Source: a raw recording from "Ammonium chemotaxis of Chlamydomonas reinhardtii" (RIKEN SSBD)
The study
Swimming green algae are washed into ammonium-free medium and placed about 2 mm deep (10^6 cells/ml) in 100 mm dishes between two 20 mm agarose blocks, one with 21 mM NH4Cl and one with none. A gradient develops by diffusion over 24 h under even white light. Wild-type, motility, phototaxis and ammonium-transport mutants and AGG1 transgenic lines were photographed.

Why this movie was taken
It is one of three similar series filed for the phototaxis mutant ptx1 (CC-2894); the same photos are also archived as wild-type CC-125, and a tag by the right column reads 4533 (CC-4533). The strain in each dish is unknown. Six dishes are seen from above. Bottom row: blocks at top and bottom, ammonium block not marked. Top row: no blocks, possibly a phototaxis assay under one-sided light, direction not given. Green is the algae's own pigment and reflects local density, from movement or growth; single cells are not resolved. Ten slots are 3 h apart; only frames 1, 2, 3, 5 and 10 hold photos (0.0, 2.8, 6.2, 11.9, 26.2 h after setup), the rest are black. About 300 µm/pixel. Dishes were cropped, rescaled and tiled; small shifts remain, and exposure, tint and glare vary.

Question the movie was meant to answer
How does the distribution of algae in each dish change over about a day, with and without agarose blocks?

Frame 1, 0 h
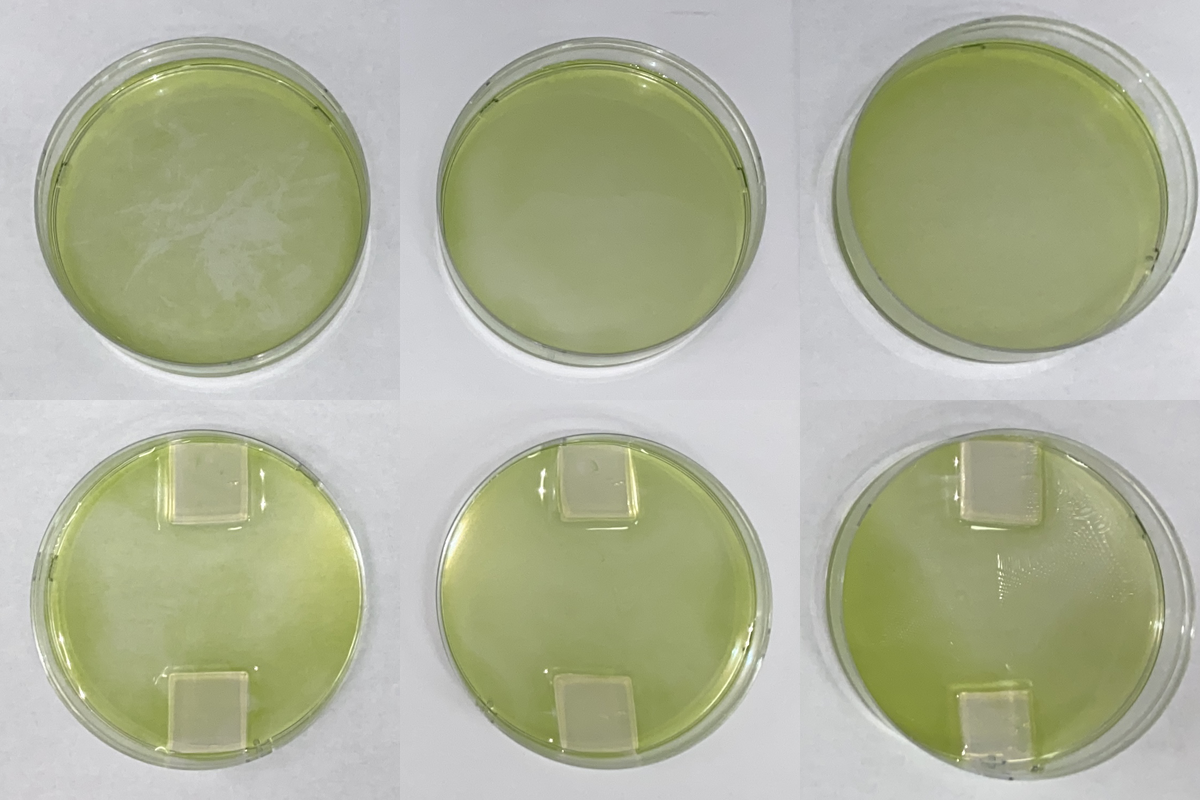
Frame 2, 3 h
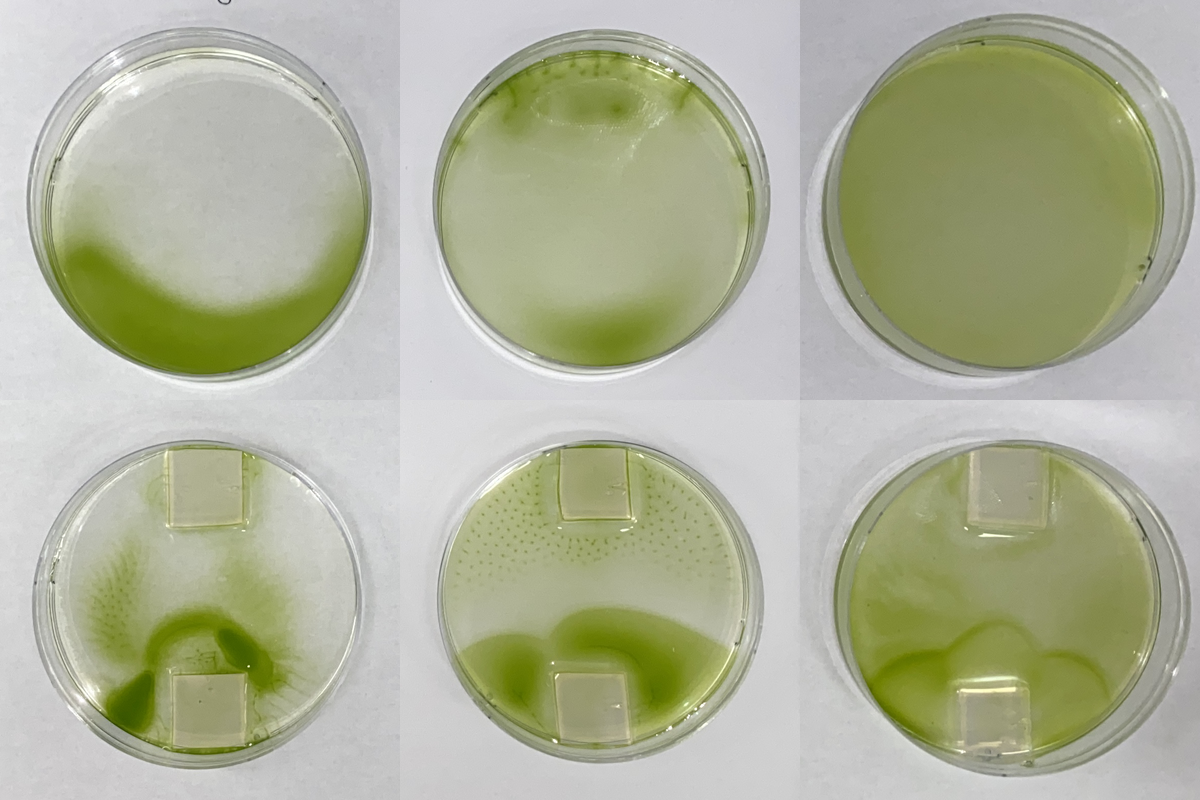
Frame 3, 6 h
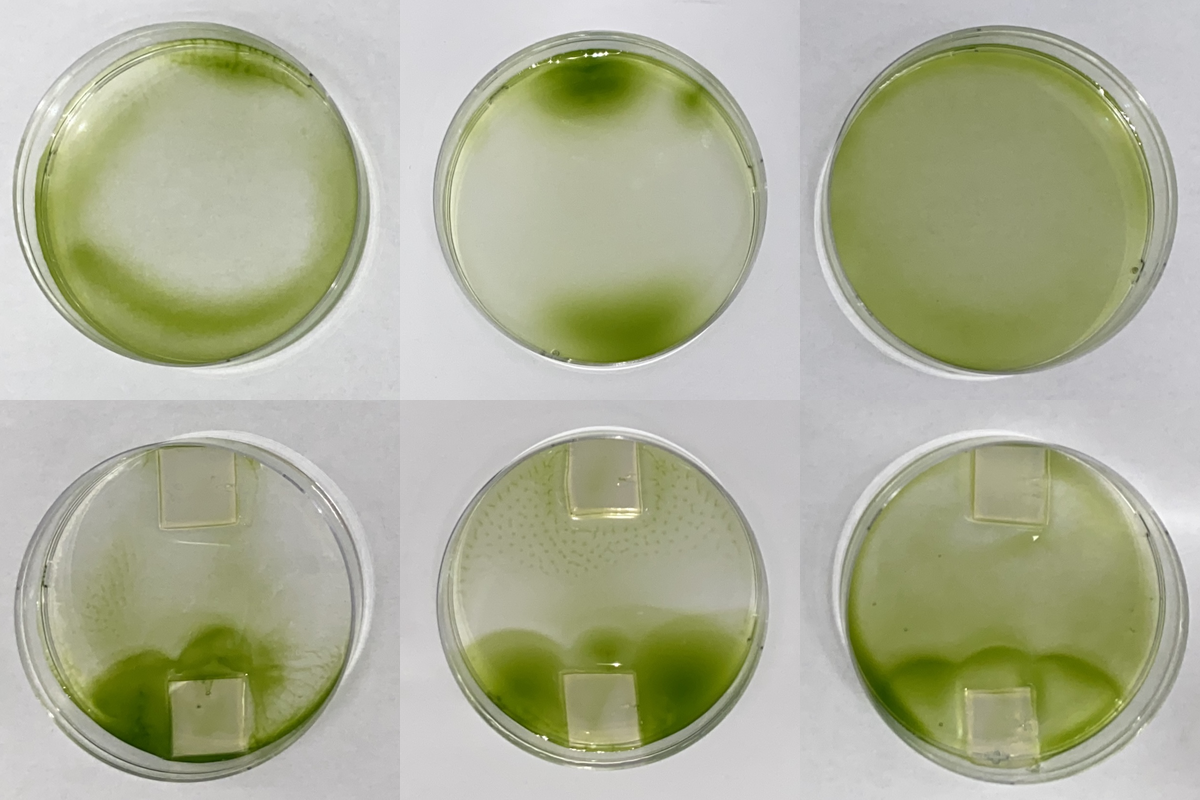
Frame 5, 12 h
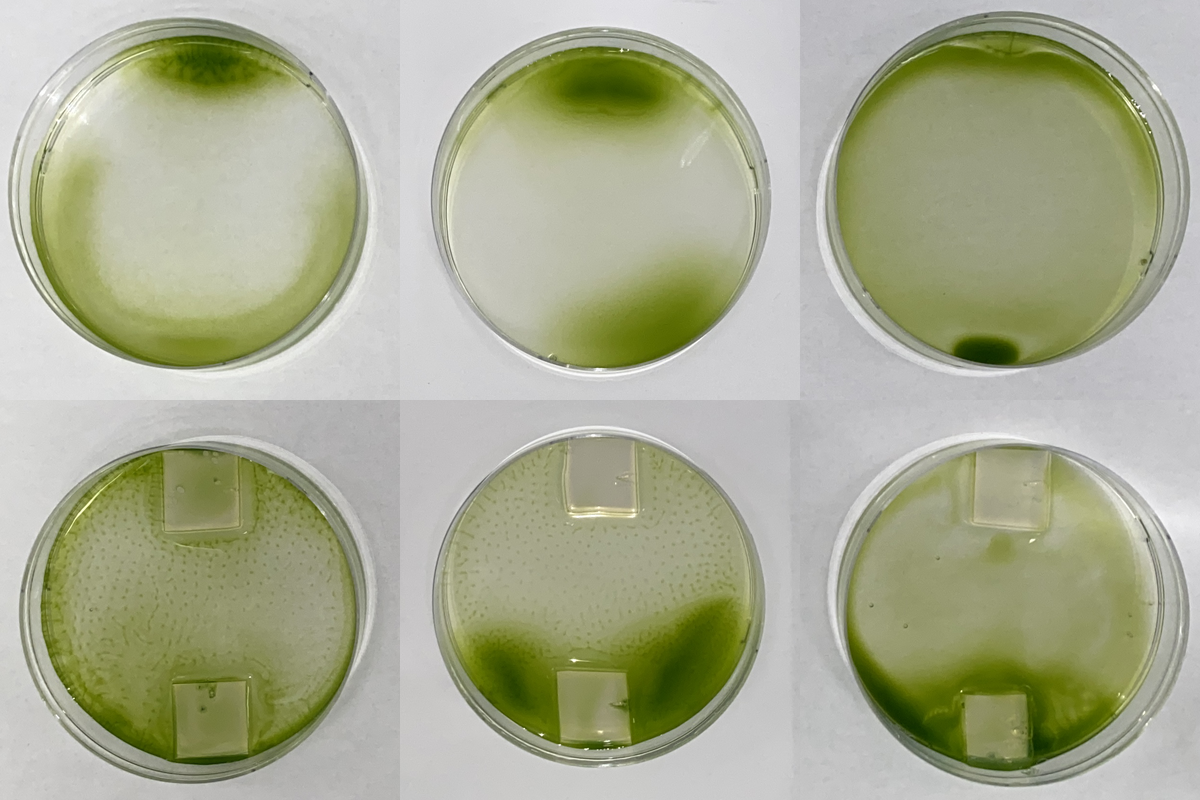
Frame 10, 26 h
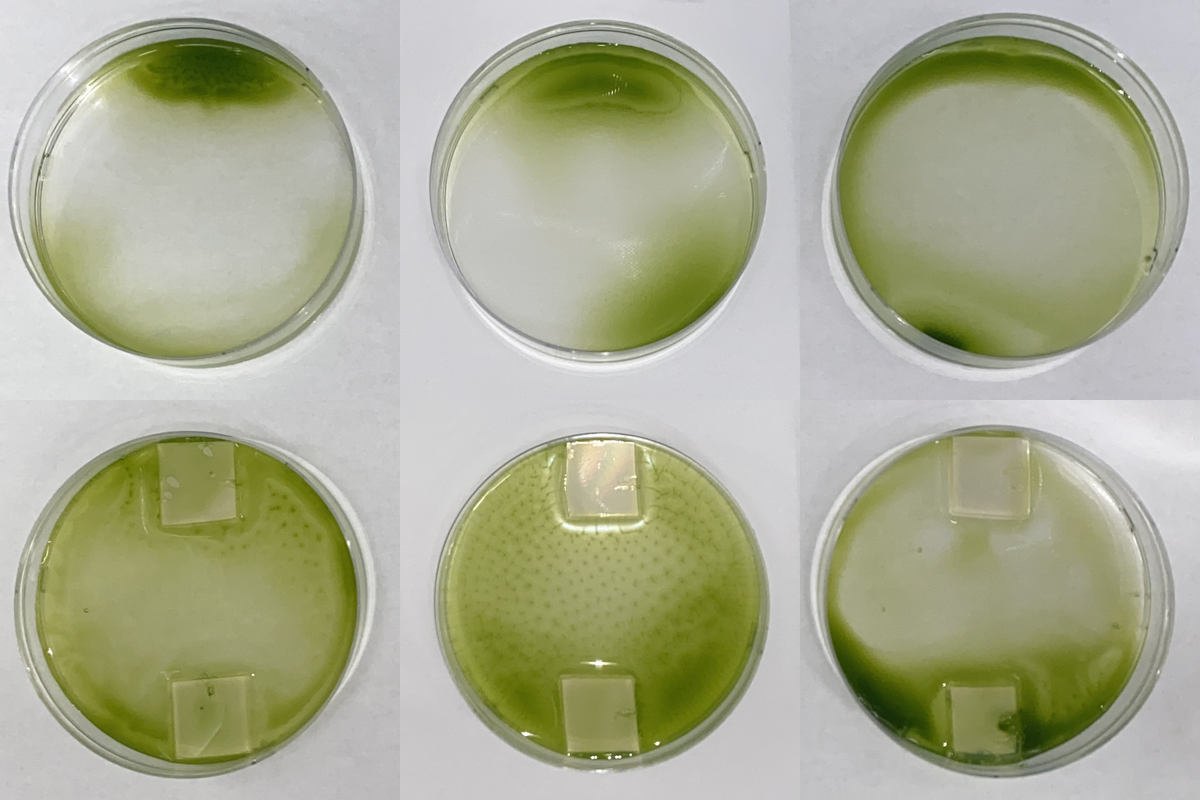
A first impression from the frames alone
The two first-column populations leave the lower side in the same time window, with and without a block. Frames: at 3 h the block-free cells crowd the lower wall and the block cells crowd the lower block. By 6 h the block-free crescent is breaking up and an upper-wall patch has begun; by 12 h that patch dominates. Between 6 and 12 h the block population leaves its lobes and spreads through the dish. Inference: if the column shares a strain and a light direction, early gathering at the lower block may combine ammonium attraction with a light preference of the same direction. When the light preference flips, the two cues would oppose each other, and dispersal would be the compromise. A timed internal change, such as nitrogen state or redox, could also weaken both responses. Early gathering in this dish is therefore weaker evidence for ammonium than gathering in the second column, whose block-free cells kept both edges.

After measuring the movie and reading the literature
Algae leave light and ammonium sides separately
In three of three experiments, algae in the left block-free dish (probably a light test) had begun to leave the lower side while those in the block dish below were still gathering there, so one shared change of light preference does not explain both dishes, although the cause itself was not tested.

The decisive tests cannot be run here: no dish has two empty blocks, a swapped source, darkness or marked light. What the photos can test is whether the two left-column dishes change together. They overlap, but do not start together.

In the block-free dish, algae crowd the lower side at 3 h, thin there by 6 h and end mainly at the upper wall. In the block dish below they gather around the lower block, most strongly at 6 h, and are spread out at 12 h. The mean pigment position (+ lower, - upper, in dish radii) at 3, 6, 12 and 26 h is +0.46, +0.11, -0.03, -0.28 without blocks and +0.16, +0.24, +0.07, -0.02 with them. From 3 to 6 h the dishes move in opposite directions, in three of three experiments and under six of six measures. The main block-dish rise is slight in the red channel. Interpolated half-times of departure are about 5-8 h without blocks and 10-18 h with them, later with blocks in three of three.

Some measurements soften this. By 6 h only about half of the block-free shift is done. In the main movie both dishes move up between 6 and 12 h. In 11_1 a lower band survives to 12 h in the block-free dish, so its last departure overlaps the block dish's. Photos 3-14 h apart make half-times rough.

Could the images produce it? Cropping, rescaling, tiling and saturation affect position by less than the shifts seen, and opposite movements within one photo are not exposure. Photos are single shots, with no averaging or projection.

The light-conflict idea is not supported. PMC10319813, which uses this assay, describes block-free dishes under a box open on one side and chemotaxis dishes from the same culture under even light. It moved the source block and found no light bias, though in two strains. That these dishes follow that layout is inferred. Column 2 gathers at the lower block without a lower-only crowd above it, and relaxes after 12 h, each in three of three. Column 3 never relaxes (0 of 3), so 6 of 9 block dishes do: a fading gradient alone is not the answer. A slow contest with stray light, or a shared internal change delayed by ammonium, remains possible.

A negative-to-positive switch after long illumination is known second-hand (Mayer 1968, cited in PMC5471259), redox control of sign is known, and accumulation peaking near 6 h was seen in lanes. What is left is a lag between two familiar behaviours in one column of unknown strain.

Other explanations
1. Shared one-sided light adding to, then opposing, ammonium (first reader). For: same initial side; paper says uneven light biases cells strongly; windows overlap in main. Against: opposite movement at 3-6 h in 3 of 3; even light in the described design; column 2 gathers without it. A slow contest, in which ammonium holds cells after the light preference turns, would also give a lag and is not excluded if stray light existed. About 10%.
2. A common internal change (nitrogen, redox, clock) acting on both, slower in the ammonium dish. For: same culture; redox can set phototactic sign. Against: lag of several to about 12 h; upward gathering strengthens rather than weakens. About 10%; not separable here.
3. Ammonium supply delays the change of light preference. Not testable; no ammonium in the block-free dish.
4. Photographic artefact. Tiling, rotation or exposure: about 3%. Opposite movement in two dishes of the same photo, blocks in place, and repeats in three experiments argue against it; rotation of the unmarked block-free dish cannot be strictly excluded for one photo but would have to recur.

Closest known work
Nearest, opened: PMC10319813. Same assay, file names matching its S7; light and ammonium assayed separately, no light bias when the source moved (two strains), normal ptx1 chemotaxis. Left over: the within-culture lag between reversal in the block-free dish and relaxation in the block dish, 3 of 3 experiments, strain unknown.
PMC11621555 (opened, passages): CC-125 in lanes under even light; accumulation index peaks near 6 h; phototaxis-defective strains chemotax normally. No paired dishes.
PMC5471259 (opened, passages): cites Mayer 1968 for a negative-to-positive switch after prolonged illumination; original not opened, so this is second-hand.
PMC8309459 (opened, passages): ROS sets phototactic sign; no ammonium dish.
PMC12664618 (opened, passages): circadian rate of phototaxis; no reversal in the passages read.
PMC4844308 (abstract only): loss of nitrite chemotaxis in gametes.

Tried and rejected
- Simultaneous departure: rejected for onset and half-time (3 of 3), but overlap at 6-12 h in main stands.
- My earlier wording that the block-free dish had 'mostly left' by 6 h: withdrawn; about half.
- My earlier general 'gradient flattening' account: narrowed, since column 3 does not relax (0 of 3).
- Uncapped ln(G/B) alone: affected by blue saturation; checked with cap and red.
- Blocks masked: unmasking them does not change the result.
- 'Column 2 is better evidence because it kept both edges': column 2's block dish also relaxes, 3 of 3.
- Strain by column: left could be ptx1 or CC-125; not resolved.
- Searches gave no paper with the paired timing.

